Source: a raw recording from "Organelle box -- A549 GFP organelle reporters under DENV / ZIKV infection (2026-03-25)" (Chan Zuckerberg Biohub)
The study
Live human A549 lung adenocarcinoma cells, each well carrying one GFP-tagged organelle marker, were imaged in 3D every 6 h on a spinning-disk confocal in two uninfected wells, one Dengue-infected well and one Zika-infected well. The collection allows organelles to be compared with and without infection.

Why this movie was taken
It is one of 18 uninfected fields with this marker, not chosen for what it shows. Left panel: GFP-tagged NPM1, a nucleolus marker, as the archive's maximum projection, which may not span the whole cell depth; gamma 0.7, fixed contrast, brightest parts can saturate. Right panel: label-free phase of the same field, one plane, reconstructed from brightfield. Scale 0.353 µm per pixel. Only 4 frames, at 0, 6, 12 and 18 h after the first frame, so cells can move, divide or detach unseen between frames. No virus was added to this well. Bleaching, drift and focus are not corrected. Fields of one well may overlap and are not independent replicates.

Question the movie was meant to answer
Without infection, what do the NPM1 signal and the cells look like over 18 h, and does anything change, as a baseline for the infected wells?

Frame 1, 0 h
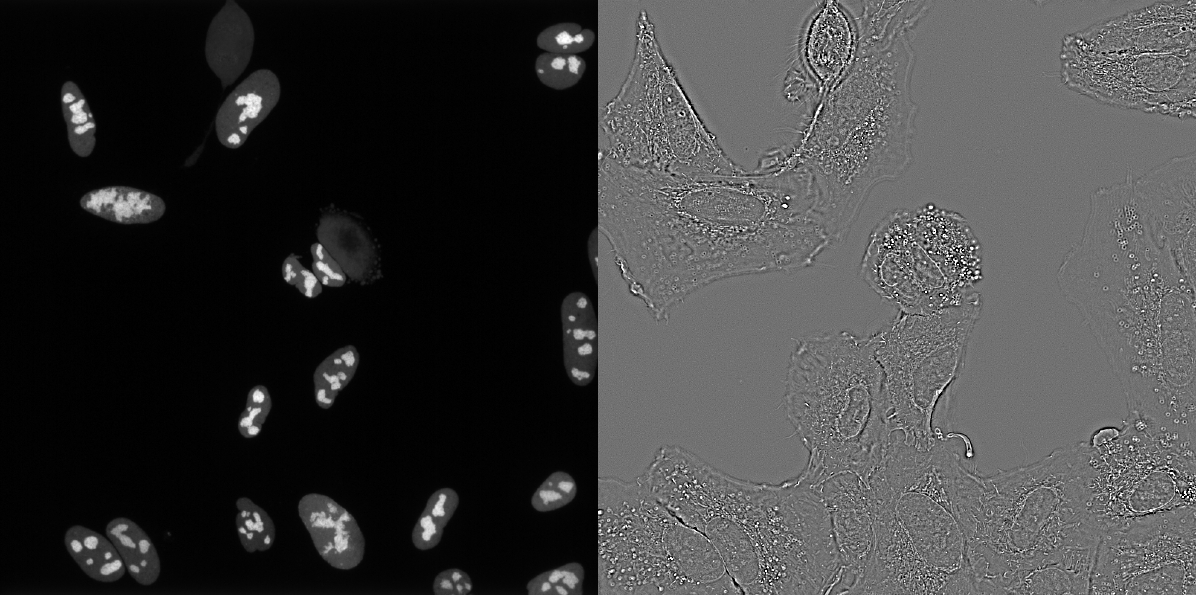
These are A549 lung adenocarcinoma cells carrying GFP-tagged NPM1, a protein concentrated in the nucleolus's outer granular component, where new ribosomal subunits are assembled. From other work, NPM1 pentamers condense with rRNA and basic ribosomal proteins [PMC4786410], exchanging constantly with a dilute nucleoplasmic pool. Nucleolar shape therefore follows rRNA synthesis, stress and cell cycle, and nucleoli disassemble in mitosis. With no virus added, these 18 h should show how much nucleoli and cells vary unprovoked.

Most cells are in interphase: they lie flat and spread, and NPM1 is concentrated in several nucleoli per nucleus over a dim nucleoplasm. Nucleolar form already varies, from separate compact bodies to a large, branching mass in the elongated left-hand nucleus, perhaps from fusion around clustered rDNA. Closely paired nuclei could be recent daughters, binucleate cells or neighbours; in the lower-left pair a cell border runs between them, so those are two cells.

Two places depart from this pattern. The compact, refractile cell at the top has faint NPM1 throughout its body and thin tail, without nucleoli. Two slightly brighter bands lie about 10 µm apart along its long axis. NPM1 partly coats mitotic chromosomes in other human cells [PMC4032110], so this is probably a cell in anaphase, although the bands are faint and dying is not excluded. The rounded, vesicle-rich cell at the centre has faint diffuse signal beside two nuclei with intact nucleoli. This could be its own thick cytoplasm, or a second cell lying against it. Later frames may separate these possibilities.

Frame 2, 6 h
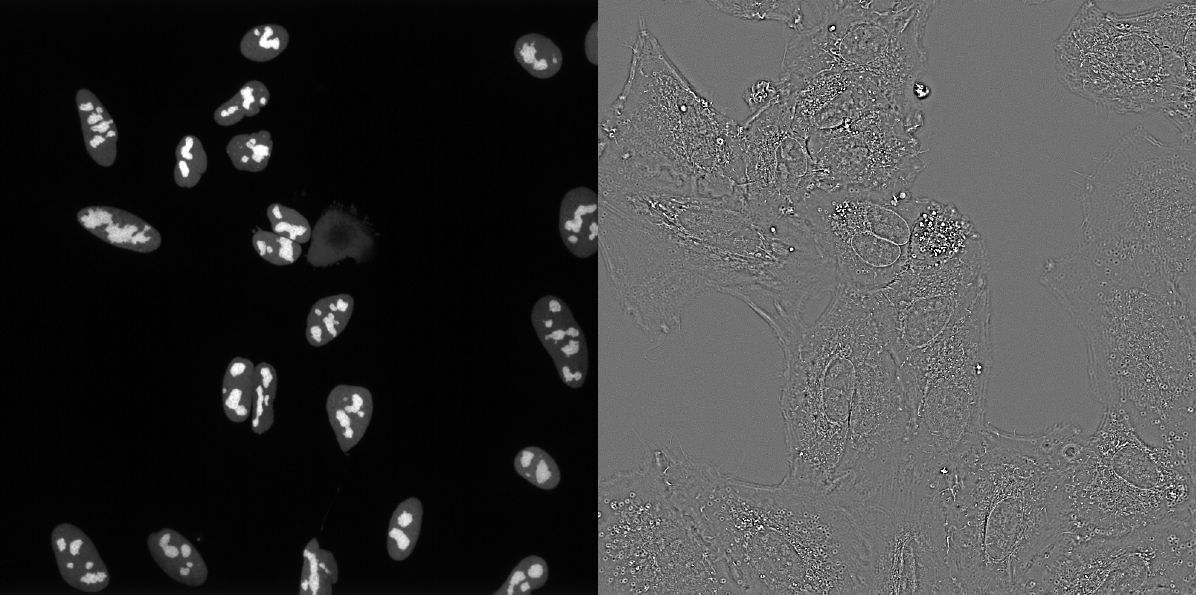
The culture appears to be proliferating and still migrating. The compact cell at the top, which had no nucleoli, is gone, and so is the large nucleus of about 350 µm² beside it. Four nuclei with well-formed nucleoli now lie in and below that region, all close to 160 µm², less than half the size of the lost one. Two divisions, the compact cell's and its neighbour's, followed by NPM1 recondensing into daughter nucleoli, fit better than death, though neither division was seen and cells could have moved in.

A teardrop nucleus below centre and one at the lower edge taper toward each other, with a faint NPM1 thread between them. This is probably a chromatin bridge between daughters that segregated incompletely, perhaps from the large nucleus no longer seen there.

The central diffuse signal now coincides with a separate, vesicle-packed cell or remnant beside the paired nuclei, not with their cytoplasm. Its persistence for 6 h without nucleoli argues against ordinary mitosis and suggests a dying or arrested cell.

The lower-left pair has moved from 14 to 35 µm apart, so these were neighbouring cells. Elsewhere, nucleoli remain distinct and irregular, including the branching mass in the elongated left-hand nucleus, so there is no general nucleolar stress response.

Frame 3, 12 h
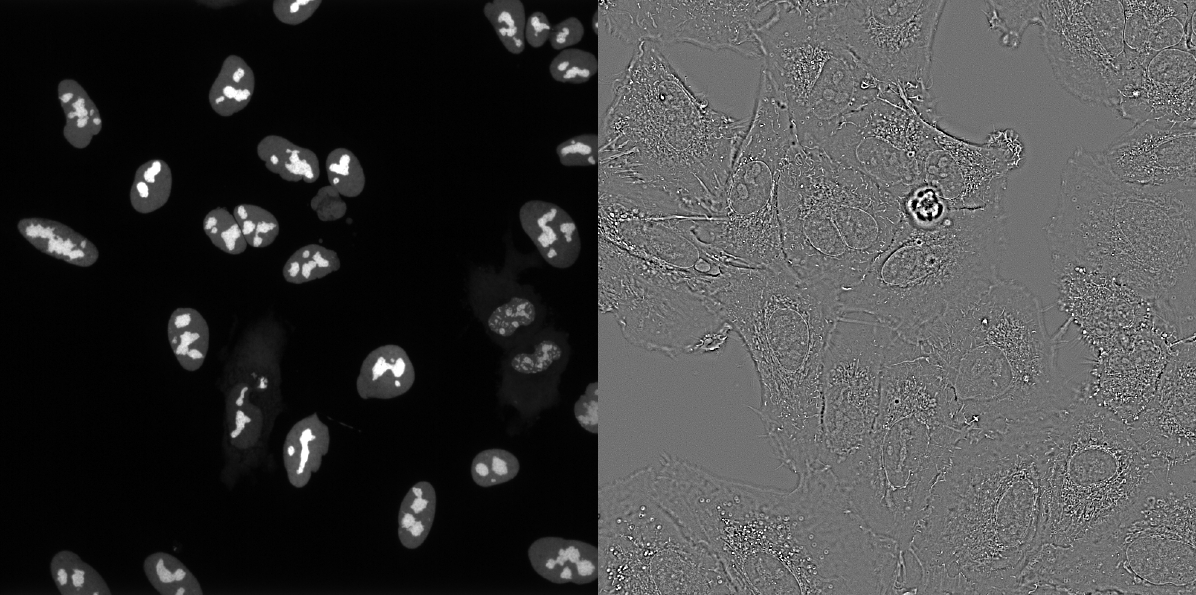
The field now catches what looks like mitotic exit. At the right, where a large nucleus lay at 6 h, two similar nuclei hold clusters of small, dim NPM1 bodies, with diffuse NPM1 filling the surrounding granular cytoplasm. NPM1 disperses when nucleoli disassemble, and in other cells daughters re-import it and rebuild nucleoli from many small foci as rRNA synthesis resumes. Stress or injury is less likely but not excluded; fusion into fewer, brighter nucleoli by 18 h would support early G1.

The narrow nucleus of the lower pair is probably now the indented one whose nucleoplasmic signal is weak while its cytoplasm is faintly labelled. Large nucleoli persist, suggesting envelope rupture with leakage of the mobile pool; the bright body beside it may be a micronucleus or herniation.

A small, refractile, lobed body without nucleoli looks apoptotic, perhaps the shrunken vesicle-packed cell. The teardrop nucleus has rounded, while a thread trails near its pointed partner, consistent with a broken bridge. The touching pair has rotated together, favouring a binucleate cell.

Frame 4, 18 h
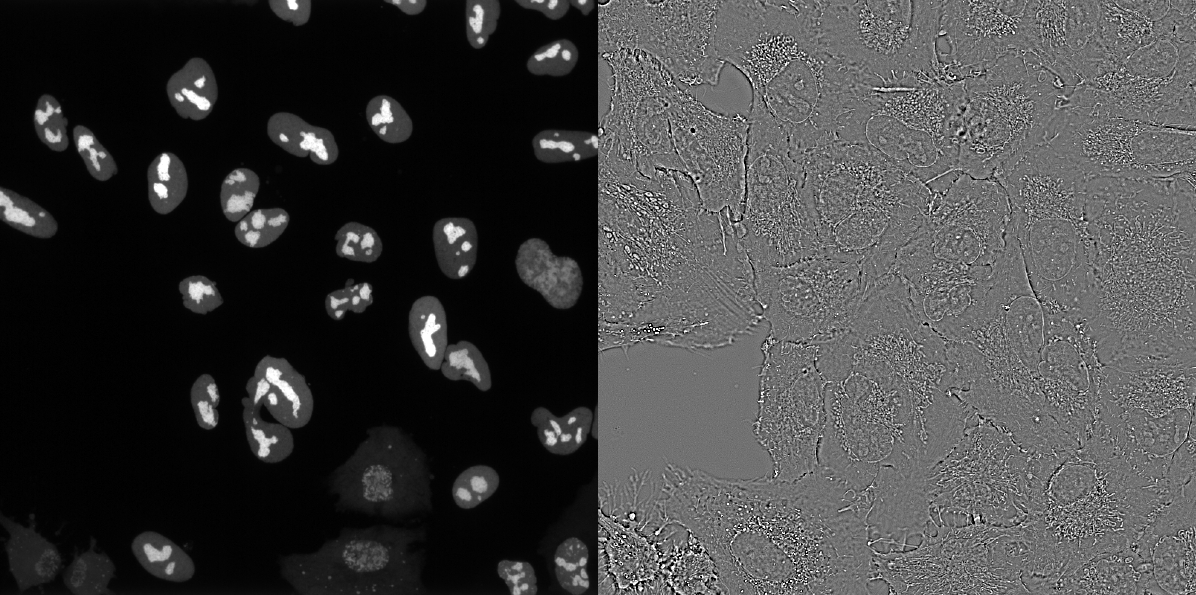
The culture keeps cycling, and NPM1 is now caught at what look like several stages of division. At the lower centre and lower-left corner, single nuclei that held bright nucleoli at 12 h have each given way to a pair with dim, finely speckled nuclei and cytoplasmic NPM1, as expected when daughters are re-importing it. The lower-left daughters are compact and drawn back on retraction fibres, with more cytoplasmic and less nuclear signal, so they are probably younger. At the lower right, two nuclei with fragmented nucleoli lie where one large nucleus was, and one has traces of cytoplasmic NPM1, probably a slightly older division. The large right-hand nucleus, probably the one with bright nucleoli at 12 h, has enlarged from about 255 to 360 µm² and holds mottled NPM1 without distinct nucleoli. Its flat cytoplasm is unlabelled, so the envelope is probably intact. Prophase fits, although nucleolar stress in this one cell is possible.

The pair from 12 h cannot be tracked, so nucleolar fusion remains untested. Near the suspected leaky cell, a deeply lobed nucleus curls round an organelle-filled hollow, with normal nucleoplasmic NPM1 and unlabelled cytoplasm. It is probably the same nucleus after envelope repair, though identity is inferred. The refractile apoptotic-looking body has disappeared; new refractile inclusions in a neighbouring cell may be its engulfed remains. The touching nuclei have rotated together again.

Visible nuclei rise from roughly 28 to 35, though migration contributes. Most retain irregular nucleoli, so scattered NPM1 dispersal belongs to the uninfected baseline.

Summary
NPM1 condenses with rRNA and ribosomal proteins in the nucleolus's outer layer and exchanges with a nucleoplasmic pool, so its distribution reports ribosome production, stress and cell cycle. Through 18 h most A549 nuclei kept bright, irregular nucleoli while cell cover rose from roughly 60-65% to about 95% of the field. Visible nuclei rose from about 19 at 0 h to 22, 28 and 35, probably through both division and immigration.

The compact cell at 0 h, with dispersed NPM1 in two faint bands, was probably in anaphase. By 6 h it and the large nucleus beside it had gone, and four nuclei of about 160 µm² occupied their area, as two divisions would give. The clearest mitotic exit in progress came at 12 h, when two matching nuclei with small NPM1 foci and cytoplasmic NPM1 lay where one large nucleus had been. By 18 h single nuclei at the lower centre and lower left had been replaced by such pairs, probably also one at the lower right, and one large nucleus had mottled NPM1, perhaps prophase. A vesicle-packed cell at 0–6 h may have become the refractile, apoptotic-looking body at 12 h, gone by 18 h.

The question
Partly. All four frames show the baseline for this field: most nuclei retain several bright or branching nucleoli over a dim nucleoplasm, with no culture-wide dispersal or rounding; median nucleolar area per nucleus stayed near 50–65 µm² without a trend. Cell number and coverage do change. Diffuse or cytoplasmic NPM1 appears in a minority of cells, most clearly at 12 and 18 h, usually in pairs consistent with division. Similar pairs occur in two fields of the other uninfected well, so such isolated cells in infected wells need not reflect virus. Occasional dying-looking cells also belong to this baseline. Six-hour gaps hide mitosis and prevent secure lineages, and uncorrected focus, bleaching and saturation limit intensity comparisons. One field cannot give reliable rates or show an infection effect.

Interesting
1. The post-mitotic cells form a graded series, from the compact lower-left pair through the spread lower-centre pair to the 12 h pair: cytoplasmic NPM1 falls about twofold as nucleolar foci brighten about threefold. Cells may spread before NPM1 re-import and nucleolar rebuilding are complete. Confidence is high for recent division and moderate for the order, since spreading also thins the cytoplasm. Image every 5 min with a histone marker and measure nascent rRNA.

2. Two tapered nuclei share a faint NPM1 thread at 6 h. By 12 h a neighbouring nucleus looks indented, with weak nucleoplasmic and faint cytoplasmic signal; at 18 h a deeply lobed nucleus nearby, probably the same one, has normal nucleoplasmic signal. A chromatin bridge may have broken and an envelope ruptured and resealed, perhaps independently. Low to moderate confidence; follow with histone, BAF and NLS reporters.

3. The elongated left-hand nucleus keeps one large nucleolar mass through 12 h and probably 18 h, when it is partly out of view, while neighbours keep separate bodies. Clustered rDNA or high rRNA synthesis might stabilise this form. Persistence is fairly secure, the cause a guess. Combine rDNA FISH, FRAP and brief low-dose actinomycin D.

